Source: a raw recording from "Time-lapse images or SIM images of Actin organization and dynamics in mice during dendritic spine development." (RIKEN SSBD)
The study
Dissociated mouse hippocampal neurons express Lifeact-EGFP (F-actin probe) and tagRFP-tagged VASP, an actin regulator, or a deletion or mutant version. They are filmed before, during and after transient latrunculin A, which sequesters actin monomers. There is one recording per construct (five); unmutated VASP is the reference and also received the drug. There is no untreated movie.

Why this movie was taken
It is the recording for GAB mutant ΔCOCO (from its name, VASP with a mutated G-actin-binding site and no coiled-coil tetramerisation region). Four panels show one field of dendrites: top left Lifeact-EGFP; top right the tagRFP construct; bottom left an unidentified label, probably a cell-filling volume marker; bottom right merge (Lifeact green, construct magenta, overlap white). Channel identities are inferred. 35 frames, listed interval 103.9 s (nominally 0-59 min; true spacing and pauses unverified). Drug dose, addition and washout times and culture age are unknown. Panels are 82 µm wide, 0.16 µm per pixel. Single plane or projection unknown; contrast fixed per channel, gamma 0.75, no bleach correction. Black margins probably come from drift alignment.

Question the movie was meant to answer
Do F-actin and this VASP mutant in dendritic spines change over the recording spanning transient latrunculin A, and if so where and when?

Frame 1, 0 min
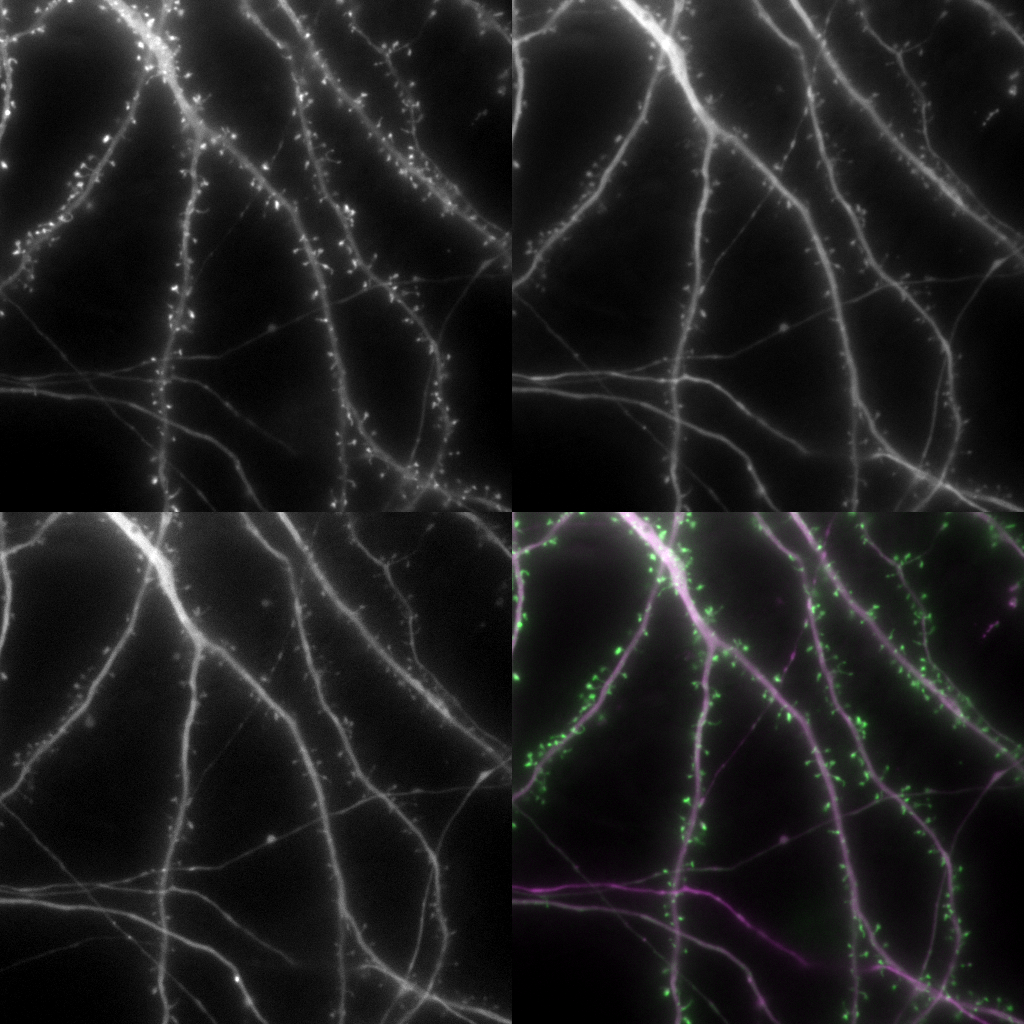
These hippocampal dendrites carry dendritic spines, the small protrusions that usually receive excitatory synapses. Each spine head is normally supported by dense, branched F-actin. In other work most of it turns over within about a minute and a smaller stable pool over about 17 min (PMC4122166), with monomers joining filament ends near the membrane while older filaments disassemble. Latrunculin A sequesters those monomers, so it tests how much spine F-actin depends on continued assembly, and washout tests how well it regrows. In a current model one arm of a VASP tetramer holds the barbed end while the others deliver actin monomers to it (PMC10340426). The ΔCOCO mutant should be impaired in both monomer delivery and tetramerisation, though its EVH1 domain and filament-binding site, if intact, could still bind partners and F-actin, and the neurons' own VASP family proteins probably remain.

At the start, probably before the drug, spines are F-actin-rich: Lifeact is concentrated in heads along nearly every spiny dendrite, well above the adjacent shafts. The mutant instead fills shafts fairly evenly and enters spines only modestly. Relative to the shaft, clearly separated heads hold about a quarter more mutant than presumed volume marker, against about three times more Lifeact. This suggests a largely diffusible protein with little spine enrichment, as expected if tetramerisation helps retain VASP on actin. Some thin, smooth processes carry the mutant with little Lifeact, probably axons or neurites with sparse F-actin or different expression.

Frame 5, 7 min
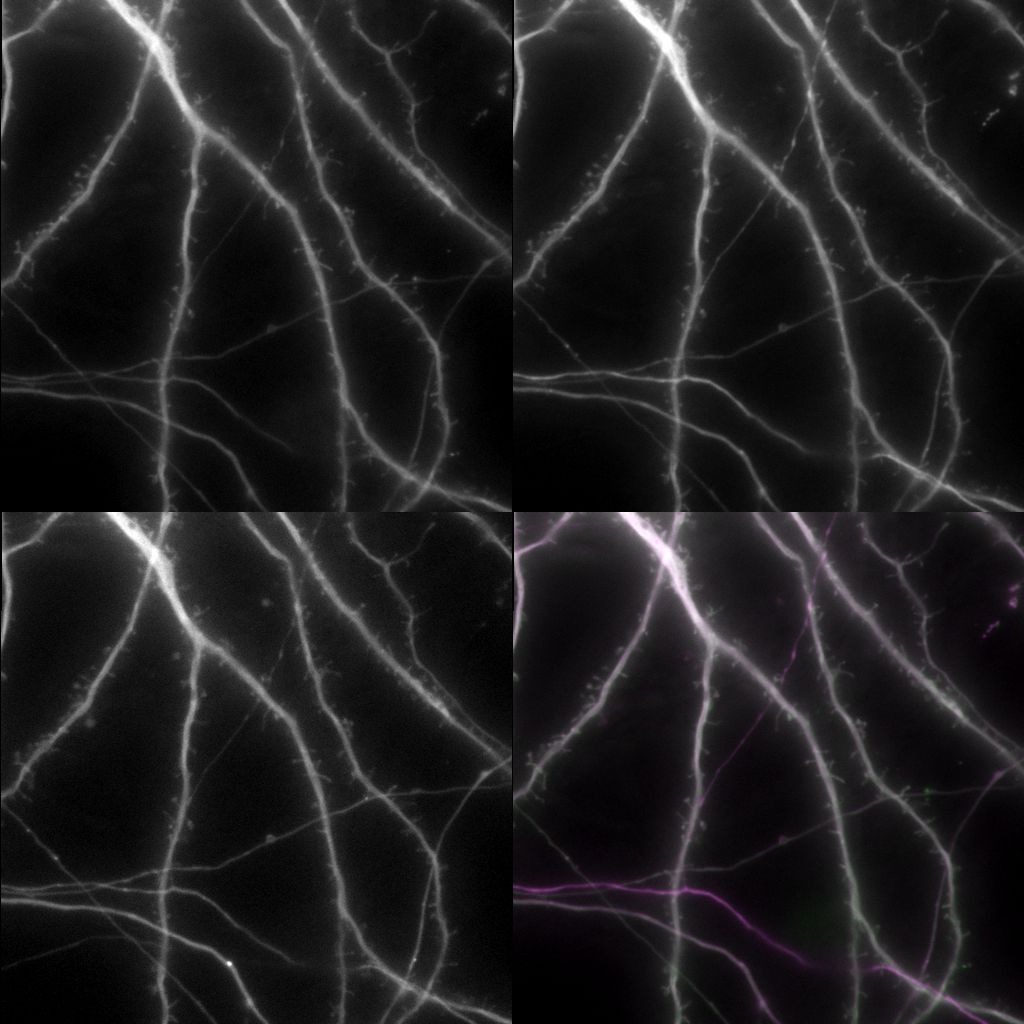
Spine F-actin collapses across the whole dendritic field, as expected once latrunculin A sequesters monomers and filaments keep disassembling without replacement. Heads keep their Lifeact enrichment through 3 min, lose about three quarters of the excess by 5 min and nearly all by 7 min, so the drug probably took effect between 3 and 5 min. Such a fast loss implies that most of this F-actin pool depends on continued assembly, and that any stable pool Lifeact reports here is small. Shafts gain about a third in Lifeact by 5 min, far more than in the other two channels, consistent with probe released from spine filaments diffusing into the dendrite. Bleaching or defocus would not produce that exchange.

Spine heads also deflate: their volume-marker signal relative to the shaft falls by about a third as the F-actin goes, so filaments were probably holding the heads open. Many spines persist as faint, thin-looking protrusions in all three channels, so the membrane outlasts most of the F-actin, perhaps held by adhesion and the postsynaptic scaffold. A few distal dendrites, chiefly toward the lower right, still show slight Lifeact excess in their spines.

The ΔCOCO mutant leaves the heads mostly in step with this volume loss. Its small excess over the volume marker also shrinks, from about 24% to about 15%, so only a minor part of it seems to have been held by spine actin.

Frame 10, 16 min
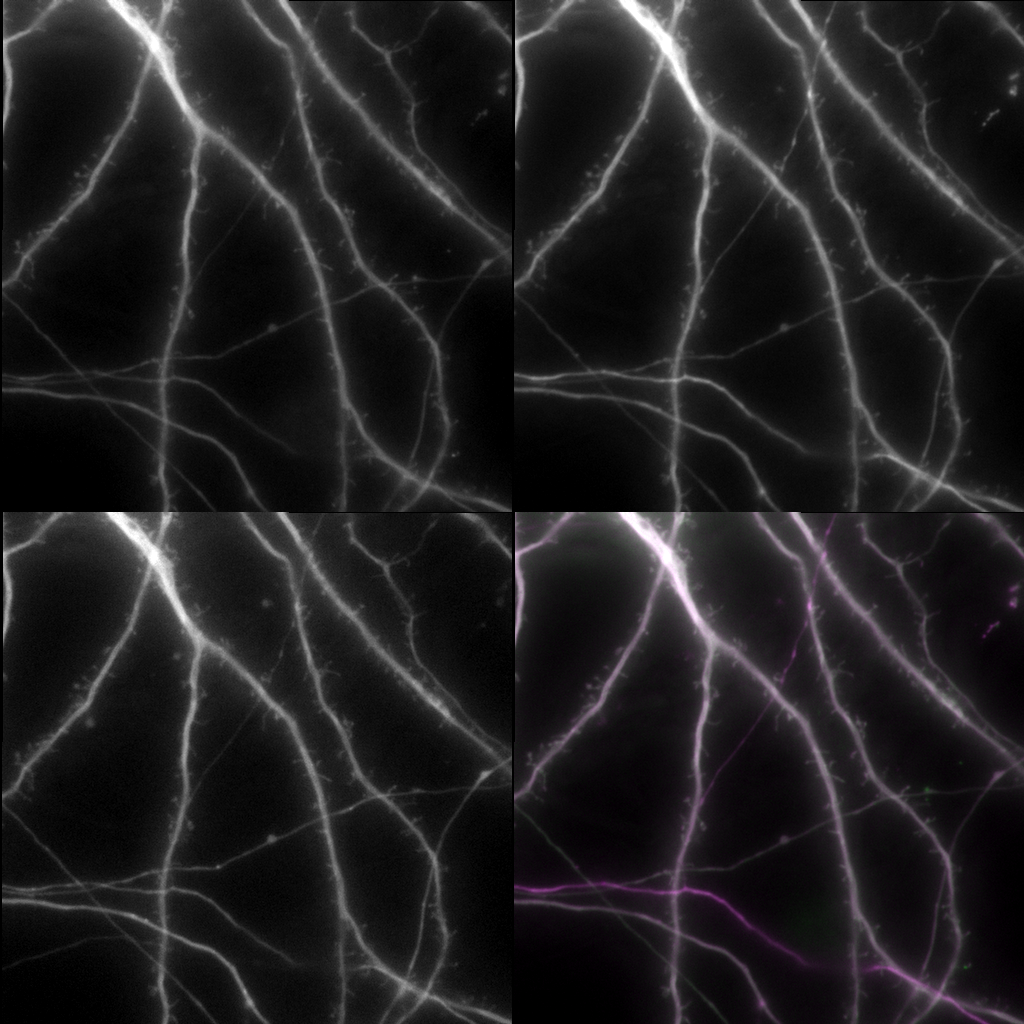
Spines stay depleted of F-actin, so the dendrites have settled into a state in which filament assembly cannot rebuild the spine network, probably because latrunculin is still present. No spine heads regain Lifeact between 7 and 16 min, and the slight excess that lingered in some distal spines fades further, most visibly along the right-hand dendrites. That residue probably represents slower-turning filaments or later drug effect there. Lifeact also weakens slightly relative to the mutant across the shafts, which bleaching could explain as well as filament loss.

Most recognisable spines remain as thin protrusions at the same sites, so their outlines survive at least ten minutes without much of the F-actin. The ΔCOCO mutant still fills shafts and faint spines without redistributing.

A bright punctum in the presumed volume-marker channel stays put in a smooth neurite until 10 min, then one appears about 7 µm along it at 12 min. If it is the same cargo, possibly an organelle, transport probably continues on microtubules.

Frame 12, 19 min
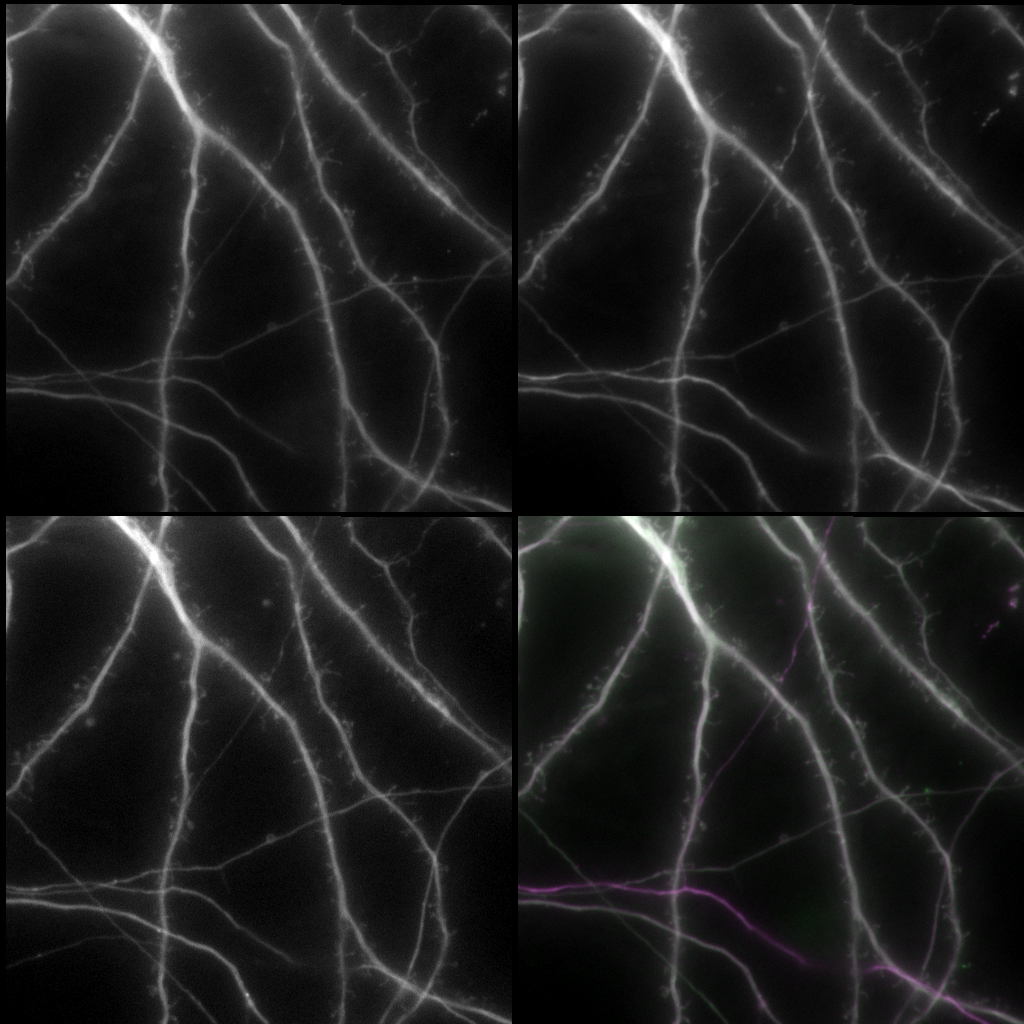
Spine F-actin has not visibly begun to regrow, so filament assembly probably remains limited by latrunculin. No spine heads brighten in Lifeact against their neighbouring shafts by 19 min, and recognisable spines still persist as faint protrusions at the same sites.

The merge turns more neutral in shafts because the mutant signal falls by about 17% between 16 and 19 min, while Lifeact in the shafts slips by only about 4% and the presumed volume marker by about 5%. The mutant dims in smooth neurites too, and the Lifeact haze between the dendrites steps up by 17 min. Such field-wide, channel-specific shifts suggest an illumination or medium change rather than actin reassembly, which should appear in spine heads. The ΔCOCO mutant itself shows no new spine enrichment relative to the volume marker.

In the lower smooth neurite, a bright volume-marker punctum at 17 min is followed by one about 12 µm further along at 19 min. Several puncta travel these neurites, so it may not be the same cargo. If it is, probably a vesicle or other organelle, long-range transport continues despite the lost spine F-actin.

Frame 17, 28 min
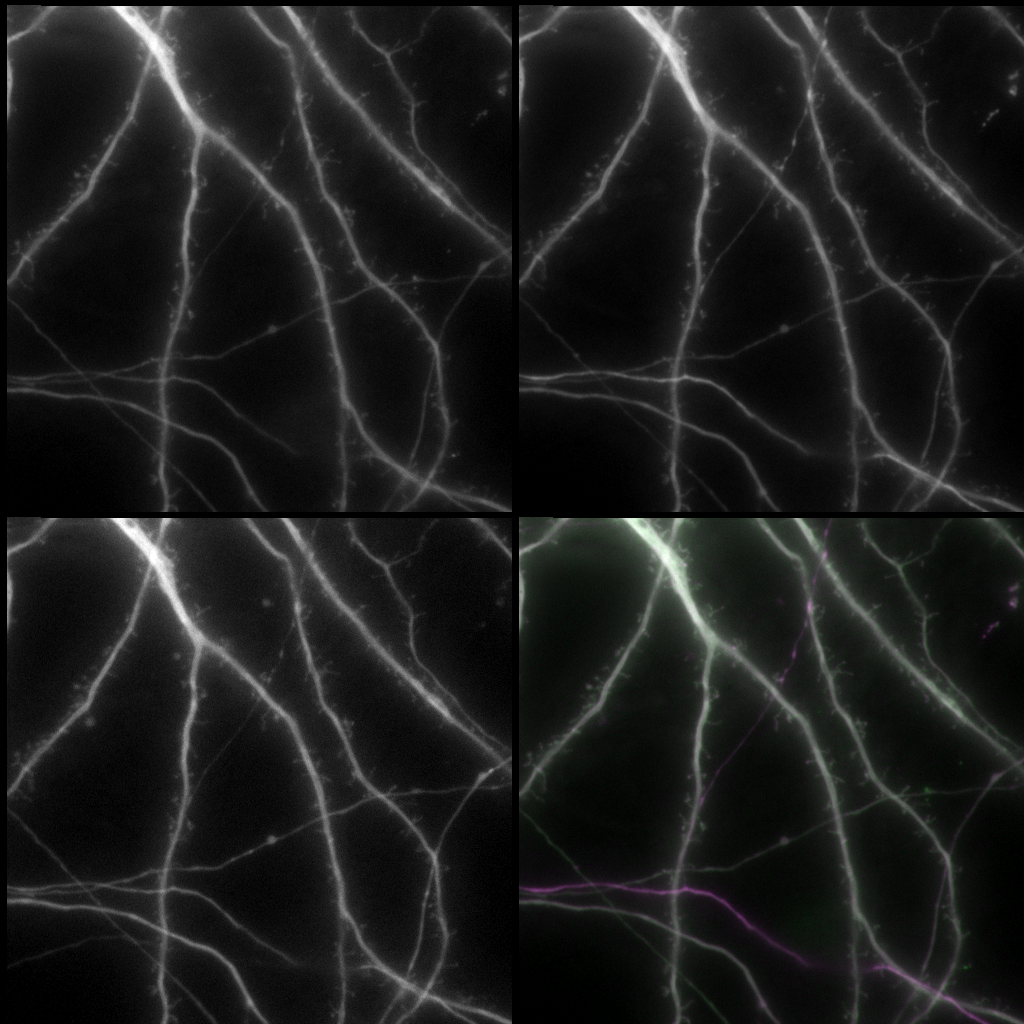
Spines remain stalled without their F-actin network: from 19 to 28 min no heads regain a Lifeact excess over their shafts, so net assembly there is still blocked or too slow to see. Recognisable spines persist at the same sites as faint protrusions, now more than 20 minutes after the collapse, so whatever holds the membrane outlasts most of the dynamic actin.

The dendrites do shift slightly further toward Lifeact relative to the ΔCOCO mutant, with the largest step from 21 to 23 min. The mutant signal dims by about 11% over the interval, in smooth neurites as well as shafts, while Lifeact ends no higher and the presumed volume marker holds steady. TagRFP bleaching or an illumination change explains this better than actin regrowth, and the steady volume marker argues against focus. The mutant still shows no Lifeact-like spine enrichment.

A varicosity on the thin crossing neurite looks brighter and more compact by 28 min than at 19-23 min. It alternates between a ring and a filled spot over this interval, which suggests passing cargo or a local volume or focus change rather than actin assembly.

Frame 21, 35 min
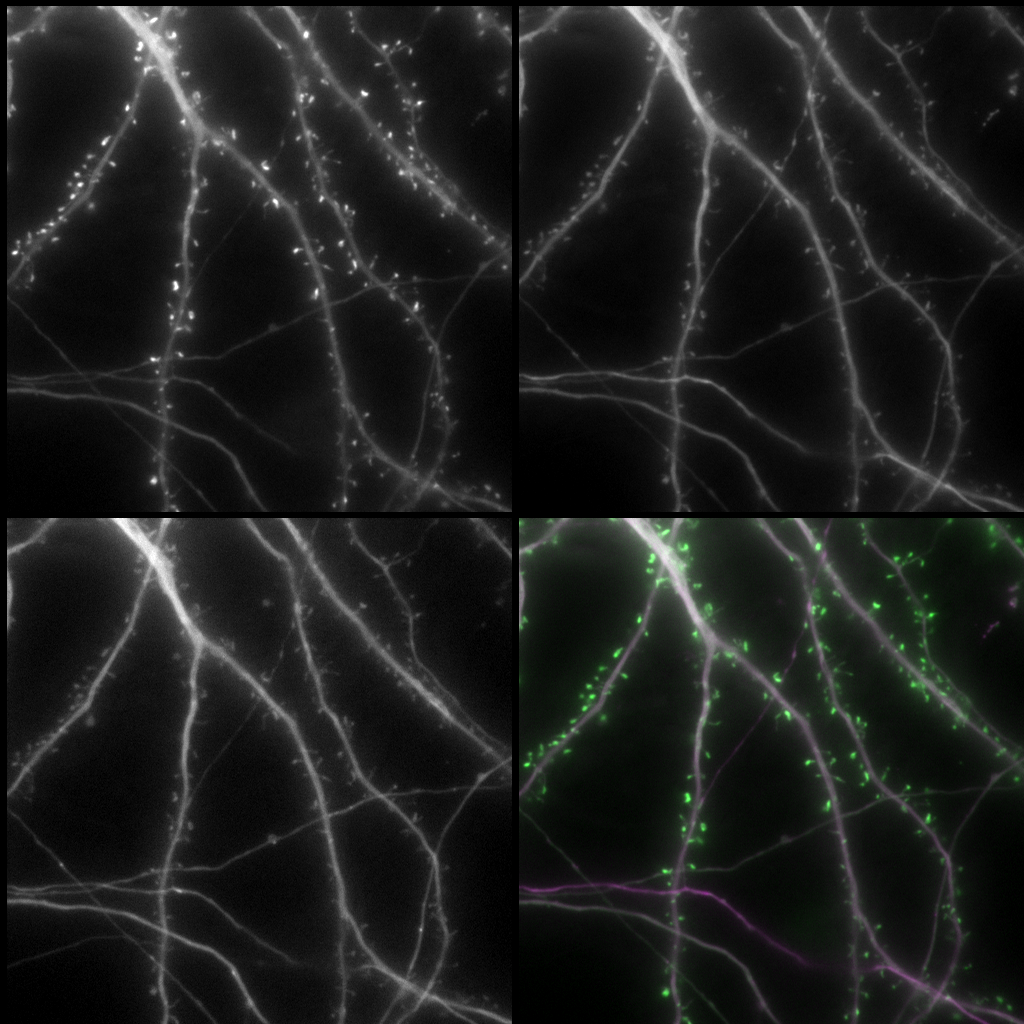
Spines rebuild their F-actin abruptly, as expected when latrunculin is washed out and sequestered monomers become available for polymerisation. Heads remain depleted through 31 min, regain about 40% of their initial Lifeact excess by 33 min and about 86% by 35 min. Washout therefore probably took effect between 31 and 33 min. At 33 min several new F-actin patches are elongated or crescent-shaped, following the outline of the collapsed spine, and they fill out into rounder heads by 35 min. Assembly therefore probably restarts along the spine membrane before the head rounds up.

Shafts lose Lifeact relative to the mutant as heads gain it, reversing the exchange seen during collapse and consistent with probe rebinding new spine filaments. Regrowth is concentrated in heads at surviving spine sites, so these probably kept their nucleating machinery. Smooth neurites show no comparable gain. The lower-right dendrites lag clearly, with only about a quarter of their initial excess back by 35 min.

Many thin protrusions regain head volume in step with the actin, suggesting that new filaments re-expand them. The ΔCOCO mutant mostly follows that volume, with an added excess of roughly 10% over the volume marker that returns as F-actin does. It shows no Lifeact-like enrichment, so regrowth does not need it strongly concentrated there; endogenous VASP may contribute.

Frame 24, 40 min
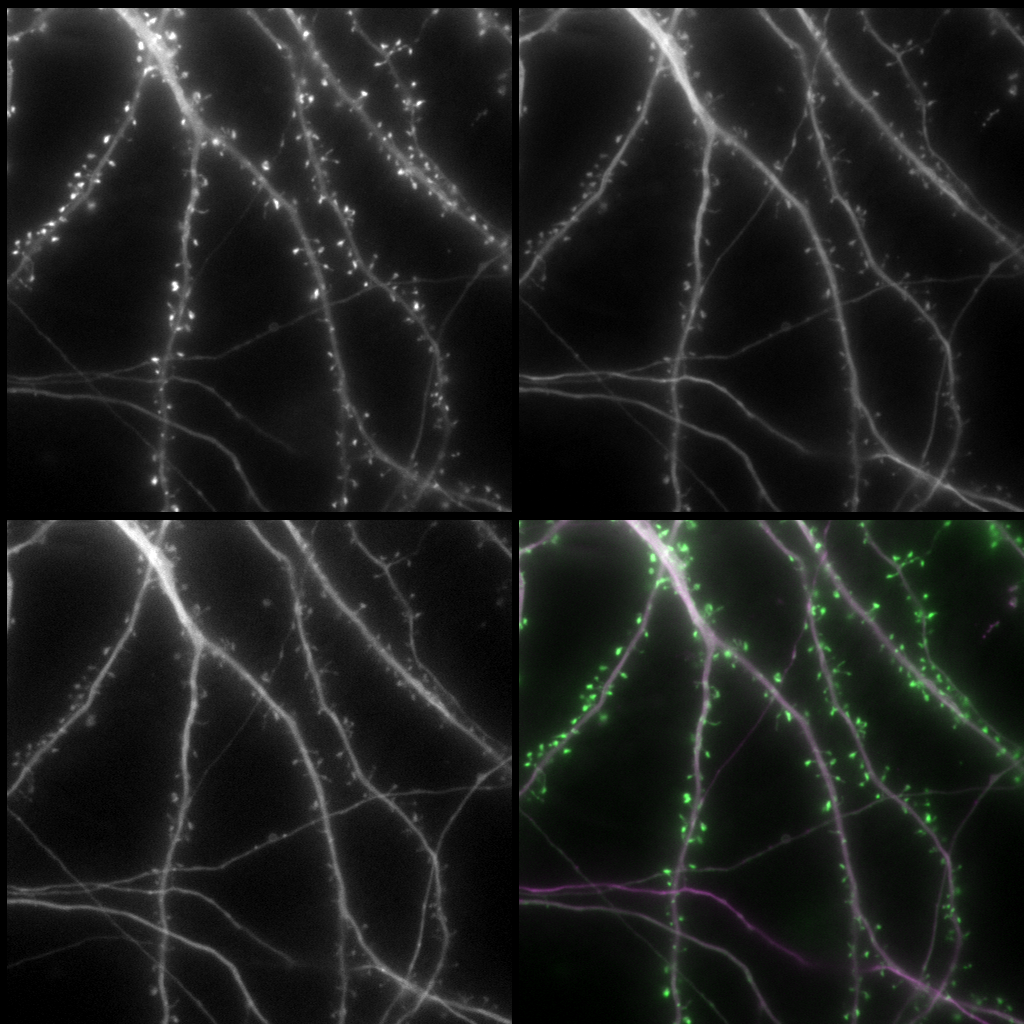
Spine F-actin regrowth reaches and then passes its starting level on most dendrites, as expected if freed monomers refill the spine network until assembly again balances disassembly. Between 35 and 38 min clearly separated heads complete their recovery, with little further gain by 40 min. By then they average about 13% more Lifeact than before the drug, and heads on the small upper-right branch hold roughly twice their initial excess. Lifeact's display limits may hide further growth in the brightest heads. The presumed volume marker in heads is also up by about 16%, so Lifeact per volume is close to its starting value: the heads look larger rather than more densely filled.

The lower-right dendrites are the exception: they climb steadily but still hold only about 60% of their initial excess at 40 min. They and the curved right-hand dendrite also kept a little spine Lifeact at 7 min. Slower local drug exchange or slower filament turnover could explain both delays.

Recovered heads are mostly at established spine sites: nearly nine in ten lie within a micrometre of an initial one. The smooth neurites still gain no comparable signal. The ΔCOCO mutant enters the re-expanded heads largely as the presumed volume marker does, with a small excess and nothing like that of Lifeact. Its signal there therefore probably reflects head volume more than binding to the rebuilt actin.

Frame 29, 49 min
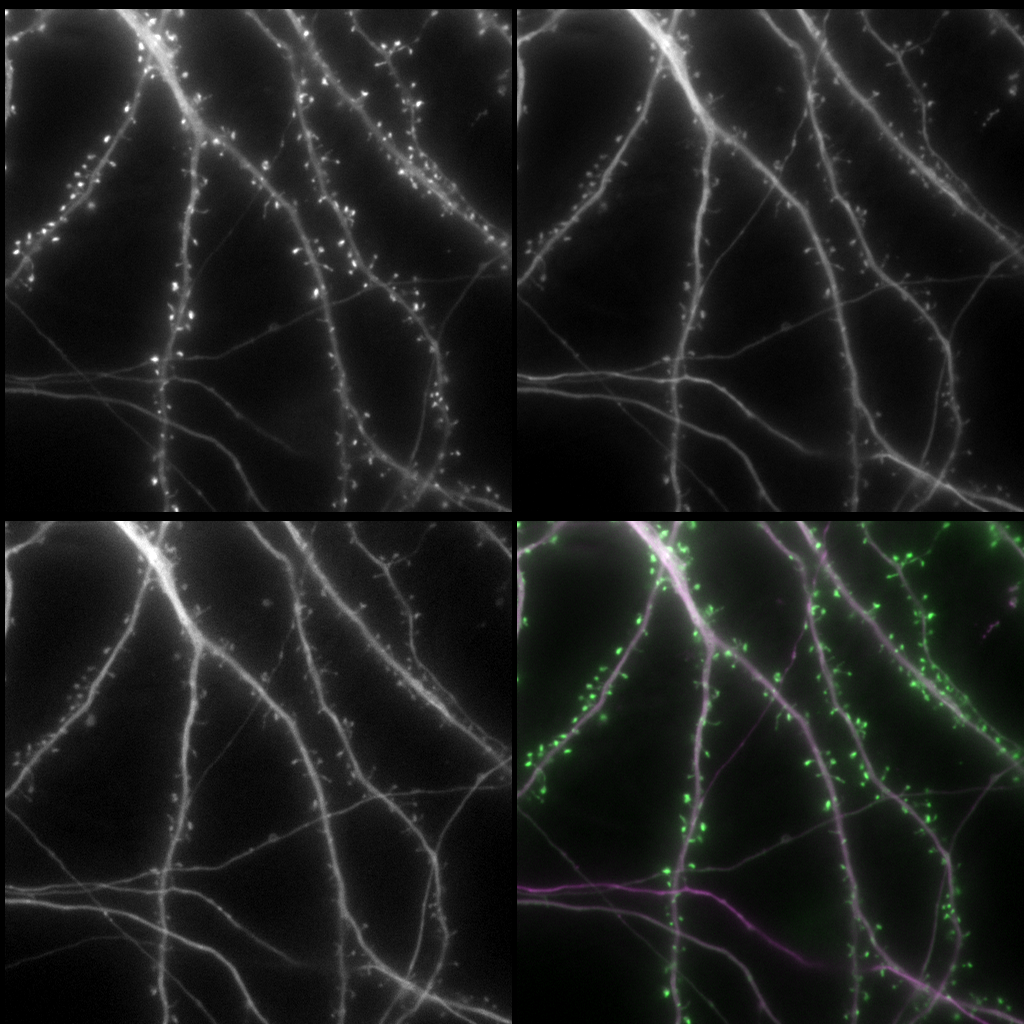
Spine F-actin holds a recovered plateau on most dendrites, as expected when freed monomers let assembly balance disassembly. From 40 to 49 min nearly all spiny dendrites keep heads with a clear Lifeact excess over their shafts, with no consistent brightening or dimming and no return toward collapse. Because these networks turn over quickly, such persistence probably reflects continuing assembly rather than static filaments, and suggests little active latrunculin remains. The lower-right dendrites are still catching up: their heads rise from about 60% to about 90% of their initial Lifeact excess. The shafts there stay equally sharp, so slower local recovery explains this better than focus.

Individual spines still vary within this balance. On the central branch, a bright head just before the dendrite bends downward loses roughly half of its Lifeact excess at about 45 min and stays weaker, while neighbouring spines remain F-actin-rich. This is probably local remodelling, though the head could have tilted out of focus.

The ΔCOCO mutant keeps its shaft-filling pattern with no new spine enrichment, so the plateau does not depend on its accumulating there.

